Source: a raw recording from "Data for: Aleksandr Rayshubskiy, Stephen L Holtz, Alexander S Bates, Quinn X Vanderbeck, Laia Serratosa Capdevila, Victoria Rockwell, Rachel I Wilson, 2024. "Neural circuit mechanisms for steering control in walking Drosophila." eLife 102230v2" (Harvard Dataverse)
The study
The paper concerns neural circuits for steering in walking Drosophila. This deposit holds 177 two-photon trials of 60.5 s from four experimental and four control flies. Its labels suggest GCaMP6f in E-PG compass neurons, with puffs (presumably ATP) meant to activate P-EN1 neurons through the ATP-gated channel P2X2; controls lack the P-EN1 driver. All of this is inferred.

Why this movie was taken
It is one trial of the collection, apparently made to test how puffs meant to activate P-EN1 affect E-PG activity; it was not picked for what it shows. The central complex of a living fly, inferred to be tethered on a ball, is imaged. The neuropil is not named (possibly the ellipsoid body, seen obliquely) and may extend out of the field. Top: green, inferred GCaMP6f (brighter when calcium rises); magenta, red detector, source unknown. Bottom: green dF/F, black-red-yellow-white for 0 to 4.5, relative to each pixel's 20th percentile. 250 frames, 0.2421 s each; each averages 3 volumes of 16 planes, so depths overlap. Inferred puffs: 2.7, 10.6, 25.5, 38.3, 59.4 s. Smoothed, no motion correction, so brain movement can alter dF/F. Scale and orientation unknown; walking not shown.

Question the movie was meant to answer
Does the level or position of the green signal change over the trial, and is any change related in time to the puffs?

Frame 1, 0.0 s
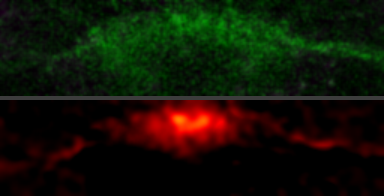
The filmed cells are probably E-PG compass neurons, whose processes fill this arched central complex neuropil, perhaps the ellipsoid body seen obliquely. In other work, each E-PG neuron has dendrites in one wedge of the ellipsoid body and sends its axon to the protocerebral bridge and gall. Recurrent excitation and broad inhibition confine activity to a single bump whose position tracks heading. P-EN1 neurons carry E-PG activity from the bridge back to the ellipsoid body with an offset, so stronger drive on one side during a turn pushes the bump around. If P-EN1 cells here carry P2X2, an ATP puff should depolarize them, and their excitation of E-PG neurons could move the bump or create a new one.

No inferred puff has yet been given in this trial; the first comes at 2.7 s. E-PG calcium is already uneven: GCaMP6f is well above its low-activity reference in a patch near the middle of the arch, while the neuropil below stays near or under that reference. This fits a spontaneous heading bump, though overlapping depths prevent assigning it to particular wedges. Thin lateral strands are also modestly raised, perhaps from active neurites, but slight brain displacement along these narrow edges could mimic that.

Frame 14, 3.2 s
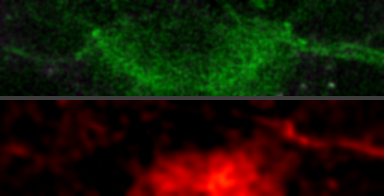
E-PG calcium rises sharply in the lower neuropil within about half a second of the first inferred puff, at 2.7 s. Just before it, the weak activity, mainly in one flank, had fallen almost to reference. GCaMP6f then brightens broadly across the lower middle and toward the opposite flank, while the original flank stays near reference above. The lateral spots and strand barely shift, which favours a calcium rise, though pressure from the puff could still move tissue in depth.

If P-EN1 cells carry P2X2, ATP probably depolarized them and they excited E-PG neurons at offset positions, while broad inhibition held down the rest. A turn by the fly could also produce this, and one puff cannot decide.

The 0.0 s bump now looks doubtful: the mid-arch signal vanished by 0.5 s as the neuropil's whole outline changed, suggesting movement in depth or a start-of-scan effect.

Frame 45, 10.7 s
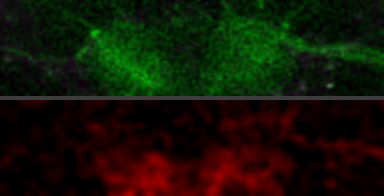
The E-PG response to the first puff is a strong transient that comes to favour one side. Calcium in the lower neuropil keeps climbing until 3.6 s, about 0.9 s after the puff, when GCaMP6f reaches a dF/F near 4 in the lower flank nearest the thicker lateral strand, with a shoulder of about 2 across the lower midline. It has halved by 4.4 s, falls steeply by 5.6 s and is near reference at 9.5 s apart from weak patches in the opposite flank. The decline, with a time constant of about 0.7 s, is slower than GCaMP6f alone would usually give, so E-PG firing probably faded over a second or so as ATP cleared and P-EN1 drive ended. No strong bump then persists in view, though one could lie beyond the field.

The beads beside the thicker strand peak slightly later, at 3.9 s, and the lateral landmarks hardly shift, so calcium entry explains the response better than tissue movement.

At 10.7 s, about when the second puff is inferred, GCaMP6f rises again in both lower flanks, more weakly and with a dimmer midline. This supports a puff-linked response, but the rise is too close to the puff for smoothed frames to order them firmly, so spontaneous activity remains possible.

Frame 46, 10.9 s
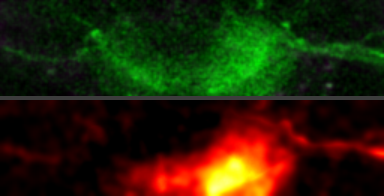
E-PG calcium now surges on one side, about 0.3 s after the second inferred puff at 10.6 s. Between neighbouring frames, GCaMP6f climbs from a weak, two-sided rise to a dF/F of about 3 to 4 in the lower flank nearest the thicker lateral strand, the flank that responded most to the first puff. A weaker shoulder crosses the lower midline, while the upper part of the other flank stays near reference. Such a steep rise suits a synchronous burst of firing. If P-EN1 cells carry P2X2, ATP probably drove them to excite one group of E-PG neurons strongly, while recurrent inhibition limited the rest.

A second rapid rise soon after a puff, in the same place, strengthens the link, though a turn by the fly could still contribute. The weaker flank narrows to a thin band because its upper part returns to its resting brightness, while the lateral landmarks hardly shift, so loss of activity accounts for the change in outline without tissue movement. The faint two-sided signal at 10.7 s was probably the start of the response, since the first response also began on both sides of the lower midline, at 2.9 s.

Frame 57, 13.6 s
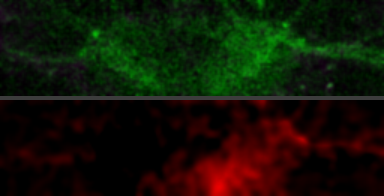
The second E-PG response completes its rise and fall in place. Calcium in the flank nearest the thicker lateral strand reaches the top of the scale (dF/F 4.5) by 11.2 s, holds until about 12.1 s, then falls to a little above 1 by 13.6 s. The strongest activity stays in the lower flank instead of travelling around the neuropil, and the upper flank quiets first. This suits a locally recruited group of E-PG neurons whose firing declines as drive fades, probably as ATP clears from P-EN1 cells.

Neurites on the same side support real calcium entry: the beads where the strand meets the neuropil brighten with a slight lag, stay near their peak from about 11.6 to 12.4 s and remain raised at 13.1 s. Thicker processes often clear calcium more slowly. The opposite strand changes little and its upper flank stays near its resting brightness, which fits broad inhibition but does not show it. The landmarks stay nearly still, so movement is probably a minor factor, but a turn could still contribute.

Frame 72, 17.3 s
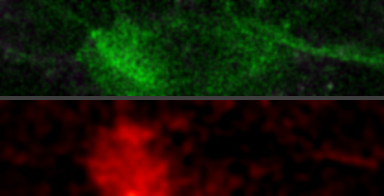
E-PG activity changes sides with no inferred puff: the last came about 5 s before the switch and the next is not due until 25.5 s. Calcium near the thicker lateral strand does not finish decaying. It persists at a dF/F of about 1 to 1.5 and spreads up and outward through that flank until 15.6 s. At 15.8 s both flanks are raised; by 16.0 s GCaMP6f has risen across the opposite flank while the first retains only a faint trace, near reference by 16.3 s. The new patch weakens briefly near 16.8 s, then strengthens, most clearly at 17.3 s.

This exchange resembles a heading bump relocating, with one E-PG group recruited as another is suppressed, probably during a turn. Late effects of ATP remain possible, and smoothing and cropping hide whether the bump travelled or jumped. Stable strand junctions argue against movement as the cause.

The puff-linked burst seems to have relaxed into sustained activity before it moved. A new puff is therefore not required for a large shift, which weakens attributing earlier ones to P-EN1 alone.

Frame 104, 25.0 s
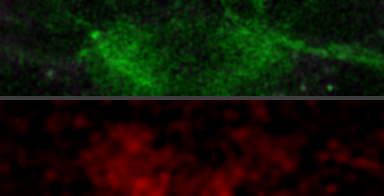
E-PG activity waxes, wanes and makes short excursions over almost 8 s with no inferred puff, so this variation probably arises within the circuit or from the fly's behaviour. Calcium in the flank opposite the thicker strand weakens by 18.5 s and is near reference at 19.9 s. GCaMP6f rises abruptly in the lower part of the same flank at 20.7 s, spreads briefly across the lower midline at 21.9 s, is strongest higher up at 22.4 s, and by 23.8 s remains mainly in an upper and an outer patch. At 24.3 s that flank has almost emptied and a compact patch sits at the upper midline.

These steps fit a heading bump that changes amplitude and drifts between neighbouring E-PG groups, mostly within one flank but briefly past either end of it. In other work, E-PG bump amplitude varies with the fly's turning speed (PMC5440168), but behaviour is not visible here, and the bump may have left the field when signal was lowest.

By 25.0 s, activity is weak and diffuse again, reaching the lower midline and faintly the other flank.

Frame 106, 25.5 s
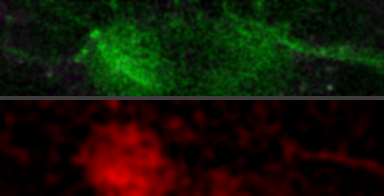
E-PG neurons in the flank opposite the thicker strand regain activity just before the third inferred puff, at 25.5 s. GCaMP6f in this flank has already climbed clearly by 25.3 s, and by 25.5 s it reaches a dF/F a little above 1, strongest in the lower part. The other flank, faintly raised at 25.0 and 25.3 s, falls close to reference, which fits a bump consolidating on one side through local excitation and broad inhibition.

The rise probably reflects spontaneous dynamics or a turn rather than ATP, unless smoothing or an error in the inferred puff time shifts the order. It shows how chance timing can make a spontaneous rise look puff-linked. The thin raised line along the thicker strand may be slight movement, since it follows a narrow process.

The puff therefore meets a moderate bump that is still growing, so any effect must be judged by a later jump or a further surge.

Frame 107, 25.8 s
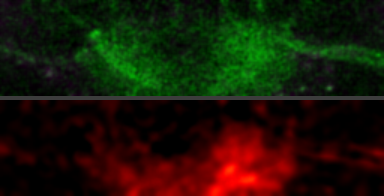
E-PG activity switches sides within one frame, about 0.3 s after the third inferred puff. GCaMP6f in the flank nearest the thicker strand jumps from near reference to a dF/F of about 2, strongest in its lower part, while the opposite flank drops from just above 1 to a weak remnant. A faint band across the lower midline links the two, but smoothing and overlapping depths hide whether the bump travelled or jumped.

This meets the test set at 25.5 s, and the recruited flank is the one that surged after the first two puffs. ATP-driven P-EN1 cells probably excited this E-PG group, which then suppressed the existing bump through broad inhibition. The spontaneous exchange near 16 s keeps a well-timed turn possible.

The falling flank also narrows to a thin band, as after the second puff, because its upper part fades to its resting brightness rather than below it, and the lateral landmarks do not shift. Its loss therefore probably reflects E-PG neurons falling silent, with little help from brain movement.

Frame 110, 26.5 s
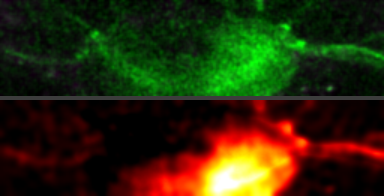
The newly recruited E-PG group keeps building calcium in place. GCaMP6f in the flank nearest the thicker strand climbs from a dF/F of about 2 to over 3 by 26.0 s, then more slowly to the top of the scale by 26.5 s, about 1 s after the puff. Activity also spreads up and outward, with a weaker shoulder across the lower midline. The opposite upper flank stays near reference, consistent with sustained broad inhibition.

The first and second puffs also ended in this flank, from different starting patterns. In other work, activating P-EN neurons in one part of the bridge moved the E-PG bump to a predictable place, so repeated local ATP drive probably explains the match. With only two broad flanks, coincidence remains possible, as does a turn.

The beads and strand on this side brighten later, clearly by 26.5 s, as after the second puff. This suggests calcium entry in these neurites, although they also sharpen, so slight movement in depth may contribute.

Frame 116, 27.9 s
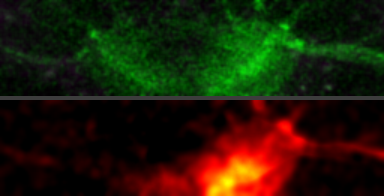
The E-PG burst peaks and begins to subside without leaving its flank. Calcium in the lower flank nearest the thicker strand is at the top of the scale until about 27.0 s, roughly 1.5 s after the puff, then eases to a dF/F of about 2.5 to 3 by 27.9 s. The upper flank quiets first and the midline shoulder weakens, so activity contracts toward its lower core. Timing and order resemble the second response, which fits ATP clearing and P-EN1 drive fading.

This decline is slower than GCaMP6f decay alone would usually give, so these E-PG neurons probably still fire at a reduced rate, sustained by recurrent excitation. The opposite flank stays near reference, so the earlier bump has not returned. Calcium rebounds briefly at 27.7 s, in the upper as well as the lower flank, while the lateral landmarks stay still; this is probably renewed firing rather than movement, though a single frame cannot settle it.

The beads peak around 26.7 to 27.0 s and then fade, supporting real calcium entry there.

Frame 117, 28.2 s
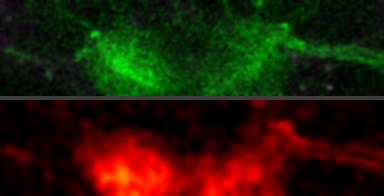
E-PG activity swaps sides again within one frame, about 2.7 s after the third puff and with no new one due until 38.3 s. The flank opposite the thicker strand jumps from near reference to a dF/F of about 2, while the puff-recruited flank falls from nearly 3 to about 1 to 1.5. One E-PG group probably wins the competition as weakening excitation and broad inhibition release the other, although smoothing hides any path between them.

The newly active flank also held the pre-puff bump. In other work, flies whose view is rotated in virtual reality typically make a corrective turn back toward their previous heading (PMC10881393), so such a turn could explain this return, as could sensory input anchoring heading. Walking is not visible. The lateral landmarks shift only slightly, so movement can add little to the exchange.

The switch near 16 s, which I treated as puff-independent, may likewise have been a delayed consequence of the second puff.

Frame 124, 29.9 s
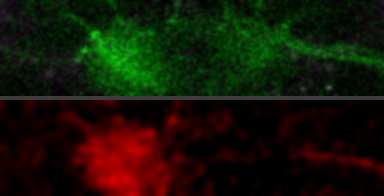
The E-PG group that regained activity at 28.2 s wins the competition outright, then settles. Calcium in the flank opposite the thicker strand climbs to a dF/F of about 3.5 by 28.4 s, while the puff-recruited flank fades to near reference by 28.7 s. This one-sided outcome fits local excitation combined with broad inhibition. Continued growth after the switch makes movement alone a poorer explanation for it.

From 28.7 s the winning group's GCaMP6f falls steadily in place, its lower core dimming last, to a little above 1 by 29.9 s, close to the level just before the puff. The decline is slow for indicator decay alone, so these neurons probably keep firing at a lower rate. The overshoot may reflect a fast turn, since bump amplitude rises with turning in other work, or release from inhibition.

A tall transient arising without a new puff shows that amplitude alone cannot identify ATP drive. The narrow raised line along the thicker strand may be residual calcium or slight displacement.

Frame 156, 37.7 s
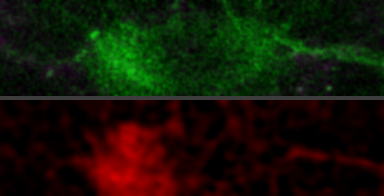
E-PG activity drifts out of one flank and returns with no inferred puff, so the circuit or the fly's behaviour is probably moving a weak bump. Calcium in the flank opposite the thicker strand declines through 33.8 s to a dF/F below 1. At 35.0 s GCaMP6f is highest in a small patch at the upper midline. By 36.4 s the original flank is near reference, and a weak band runs from that patch into the upper part of the other flank. By 37.7 s activity is back in the first flank, a little above 1.

The intermediate midline step suggests a bump moving between neighbouring E-PG groups, perhaps during slow turns, whereas the puff-linked bursts began in a lower flank. The return path is not resolved. The midline patch also flickers at 32.6 s, and the flanks change outline, so movement in depth may contribute.

The fourth puff, due at 38.3 s, should meet a moderate bump in the same flank as the third did, a useful repeat test.

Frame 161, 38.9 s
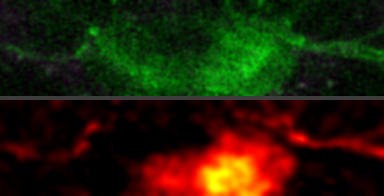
E-PG activity changes sides again after a puff, and this time an intermediate step is visible. The moderate bump in the flank opposite the thicker strand persists at 38.4 s, about when the fourth puff is inferred (38.3 s). By 38.6 s that flank has emptied above, and GCaMP6f rises in two patches straddling the lower midline. By 38.9 s the lower flank nearest the thicker strand reaches a dF/F of about 3, leaving a weaker shoulder across the midline.

This repeat of the third puff's result, from a similar starting bump, strengthens the case that ATP-driven P-EN1 cells excite a consistent E-PG group while broad inhibition silences the rest. The two-sided step resembles the onsets at 2.9 and 10.7 s, so P-EN1 drive may first reach E-PG groups on both sides of the lower midline before one wins; a bump sweeping through is equally possible.

The whole brain is abruptly displaced at 38.1 to 38.4 s, just before or as the puff is given, and has only partly settled by 38.9 s. Strand signals are therefore unreliable here, and some of the old flank's loss may be movement. The fly probably moved, so a turn is harder to exclude than at the third puff, but the displacement cannot account for a rise this large.

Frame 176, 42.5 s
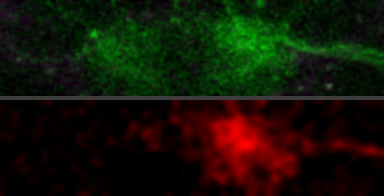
The fourth puff's E-PG burst completes in its own flank, then gives way to modest activity higher in that flank instead of an immediate side switch. Calcium in the lower flank nearest the thicker strand reaches the top of the scale by 39.1 s, about 0.8 s after the puff, while the shoulder across the lower midline rises above 2, the strongest so far. The core falls to about 1 by 41.8 s. The upper flank quiets first, as before. This fourth similar time course suits ATP drive onto P-EN1 cells that fades over a couple of seconds, with the slow decline implying continued E-PG firing.

By 42.5 s GCaMP6f has risen again to about 1.5, now in the upper flank, as after the second puff. The bump has probably shifted to neighbouring E-PG neurons, since the brain has settled again and the lower part dims as the upper part brightens.

The opposite flank remains near reference 4.2 s after the puff, so the return 2.7 s after the third puff is not a fixed aftereffect; behaviour or sensory input may decide it.

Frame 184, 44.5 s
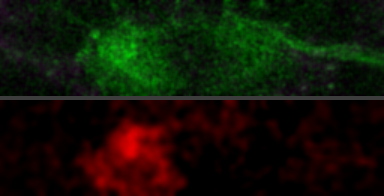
The E-PG bump probably moves back to the flank opposite the thicker strand by way of the upper midline, about 4.5 to 6 s after the fourth puff and with no new one inferred. By 42.8 s the old flank weakens as a band of raised GCaMP6f crosses the upper midline. Calcium stays low and spread over both sides until 43.5 s. A patch then brightens at the upper midline at 43.7 s and peaks at 44.0 s, with the rest of the neuropil near its resting level. The adjoining upper flank joins it at 44.2 s, and by 44.5 s only the opposite flank is active, at about 1.5.

With the puff-linked step through the lower midline, this suggests one full circuit of a ring, as expected for ellipsoid body E-PG dendrites. The path is not entirely clean, because the destination rises faintly before the midline patch peaks.

Activity has now returned here after three puffs at different delays, so a corrective turn or sensory anchoring is plausible, though walking is unseen.

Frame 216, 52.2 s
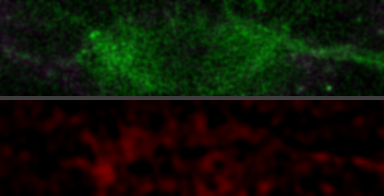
E-PG activity fades and shifts over nearly 8 s without an inferred puff, so the decline probably reflects circuit dynamics or behaviour. Calcium in the flank opposite the thicker strand stays near a dF/F of 1.2 to 1.5 until 45.7 s and contracts toward its upper part by 47.1 s. Activity spreads over the upper midline at 47.6 s and into both upper flanks at 47.9 s, then weakens in the old flank by 48.4 s. At 49.6 s the flank is nearly silent below, while GCaMP6f peaks in a compact upper-midline patch with a weak tail into that flank. Both flanks are moderately raised at 50.8 to 51.0 s, after which the opposite flank alone regains about 1 at 51.3 s. By 52.2 s only weak, scattered signal remains.

A bump drifting to the midline and back while losing amplitude would fit, perhaps as the fly slows or stops. Two separated flanks active together fit a single bump less well; an unresolved transition within the averaged frames could produce them. The landmarks stay still, so displacement in the imaging plane does not explain these shifts.

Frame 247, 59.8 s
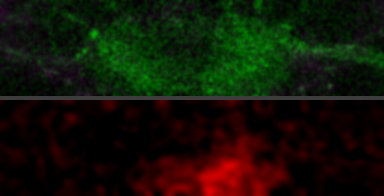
E-PG activity stays low and drifts around the upper neuropil, then reappears in the lower neuropil about 0.4 s after the fifth inferred puff, at 59.4 s. The signal along the upper arch and strands at 53.5 to 54.0 s is largely brain movement: the whole tissue is displaced and returns within a second, with no puff. From about 55 s GCaMP6f is raised across the upper midline and the upper flank opposite the thicker strand. It is compact near the midline at 57.3 s, extends down that flank to about 1 near 58.1 s, and by 59.0 s has withdrawn to the upper midline. This fits a weak bump drifting between neighbouring E-PG cells, perhaps during slow turns.

At 59.3 to 59.5 s only a faint signal along the upper arch is left, and both lower flanks are silent. By 59.8 s the lower flank nearest the thicker strand and the adjoining lower midline reach about 1.5. The rise therefore begins in the first frame after the puff. The earlier puffs recruited the same flank, so consistent ATP-driven P-EN1 excitation becomes more likely, although a turn remains possible.

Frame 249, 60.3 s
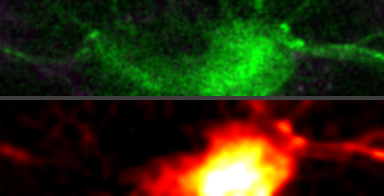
The E-PG burst after the fifth puff builds steeply in place. Calcium in the lower flank nearest the thicker strand rises from a dF/F of about 1.5 to above 3 by 60.0 s and to the top of the scale by 60.3 s, about 0.9 s after the puff. A weaker shoulder crosses the lower midline, while the opposite flank stays near reference, consistent with broad inhibition. The second, third and fourth puffs drove the same flank just as high within about a second; the first drove it almost as high, to about 4, with a relatively stronger midline shoulder. Consistent ATP-driven P-EN1 excitation is therefore the likeliest explanation, although a startled turn or a direct effect of the puff would need the driverless controls to exclude.

The beads and strand on this side brighten one to two frames behind the neuropil, with about the same delay as after the second puff. Fine branches sharpen and the far strand also brightens, so movement in depth may add to calcium entry there. The trial ends before this burst's decay or any return of the bump can be seen.

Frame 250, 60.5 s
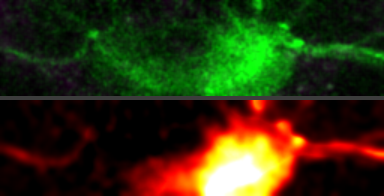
The E-PG burst is still near its height when the trial ends, about 1.1 s after the fifth puff, and calcium is now rising most clearly in neurites beside the neuropil. GCaMP6f in the lower core stays at the top of the scale, which hides any further rise there, and activity spreads slightly up the same flank. The outer bead at the junction with the thicker strand climbs from a dF/F of about 2 to 3, and a process above the flank also brightens. This lag resembles earlier responses and probably reflects calcium building up in thicker E-PG processes. The far strand is still raised beside a silent flank, so some movement in depth may add to it.

Over the trial, E-PG level and position both change. All five puffs are followed within about half a second by a rise that ends strongest in the same lower flank, which favours consistent P-EN1 drive, but switches between puffs show that the bump also moves without one.

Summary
The imaged cells are probably E-PG compass neurons. In other work, local excitation and broad inhibition confine their activity to one heading bump, which P-EN1 neurons help shift (offset excitation: PMC5440168). Here calcium was mostly one-sided. After all five puffs (2.7, 10.6, 25.5, 38.3, 59.4 s), GCaMP6f rose steeply in the lower neuropil within about half a second and became strongest in the lower flank nearest the thicker strand. The first response peaked near a dF/F of 4 at 3.6 s, with a strong midline shoulder; the other four reached the top of the scale within about a second. The first four subsided over several seconds; the last was cut off by the trial's end. Between puffs, activity moved to the opposite flank near 16.0, 28.2 and 44.5 s, waxed and waned there, and at times appeared at the upper midline (24.3, 35.0, 44.0, 49.6 s). ATP-driven P-EN1 excitation probably recruits the same E-PG group each time, while circuit dynamics or turning move the bump otherwise. The brain was clearly displaced only near 38.1 to 38.6 s and 53.5 to 54.0 s; elsewhere movement in the imaging plane was small.

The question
Largely answered for timing, not for cause. Level and position both clearly change: activity lies in one flank at 17.3 s, in the other at 27.9 s and in neither lower flank strongly at 49.6 s. The relation to puffs is strong but not exclusive. The same lower flank was quiet as each of the five puffs was given and began to rise in the next frame; its activity peaked at 3.6, 11.6, 26.7 and 39.2 s and was still near its height at 60.5 s. An existing bump on the other side was replaced at 25.8 and 38.9 s. However, switches at 16.0, 28.2 and 44.5 s came without a new puff. In one trial each from two other experimental flies, activity on this side likewise rose on average after puffs. In two trials of one control fly without the P-EN1 driver, large bursts recurred in a similar place, but most began before a puff or far from one, and on average activity did not rise after puffs. This supports P-EN1 drive and shows that the place and size of a burst alone do not. Inferred puff times, unseen walking and so few controls leave causation unproven.

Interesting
1. After the second to fourth puffs, E-PG activity returned to the opposite flank about 5.4, 2.7 and 6.2 s later. This could be corrective turning, sensory anchoring or release from inhibition. The returns are fairly certain, their cause is not. Align bump position with ball rotation and visual cues, and repeat in darkness.

2. The bursts outlast expected GCaMP6f decay, and after the second and fourth puffs activity persists higher in the same flank (15.6, 42.5 s). Recurrent excitation may sustain firing, or ATP may linger. Confidence is moderate. Image P-EN1 and E-PG calcium together, vary puff length, and release P-EN1 drive abruptly with light.

3. Several responses begin on both sides of the lower midline (2.9, 10.7, 38.6 s) before one flank dominates. P-EN1 drive may reach E-PG groups on both sides, with inhibition choosing one, or a bump may sweep through. Confidence is low, because each step lasts one smoothed frame and the brain moved at 38.1 to 38.6 s. Use faster imaging with separate depth planes, motion correction against a calcium-insensitive red marker, and puffs aimed at single bridge glomeruli.

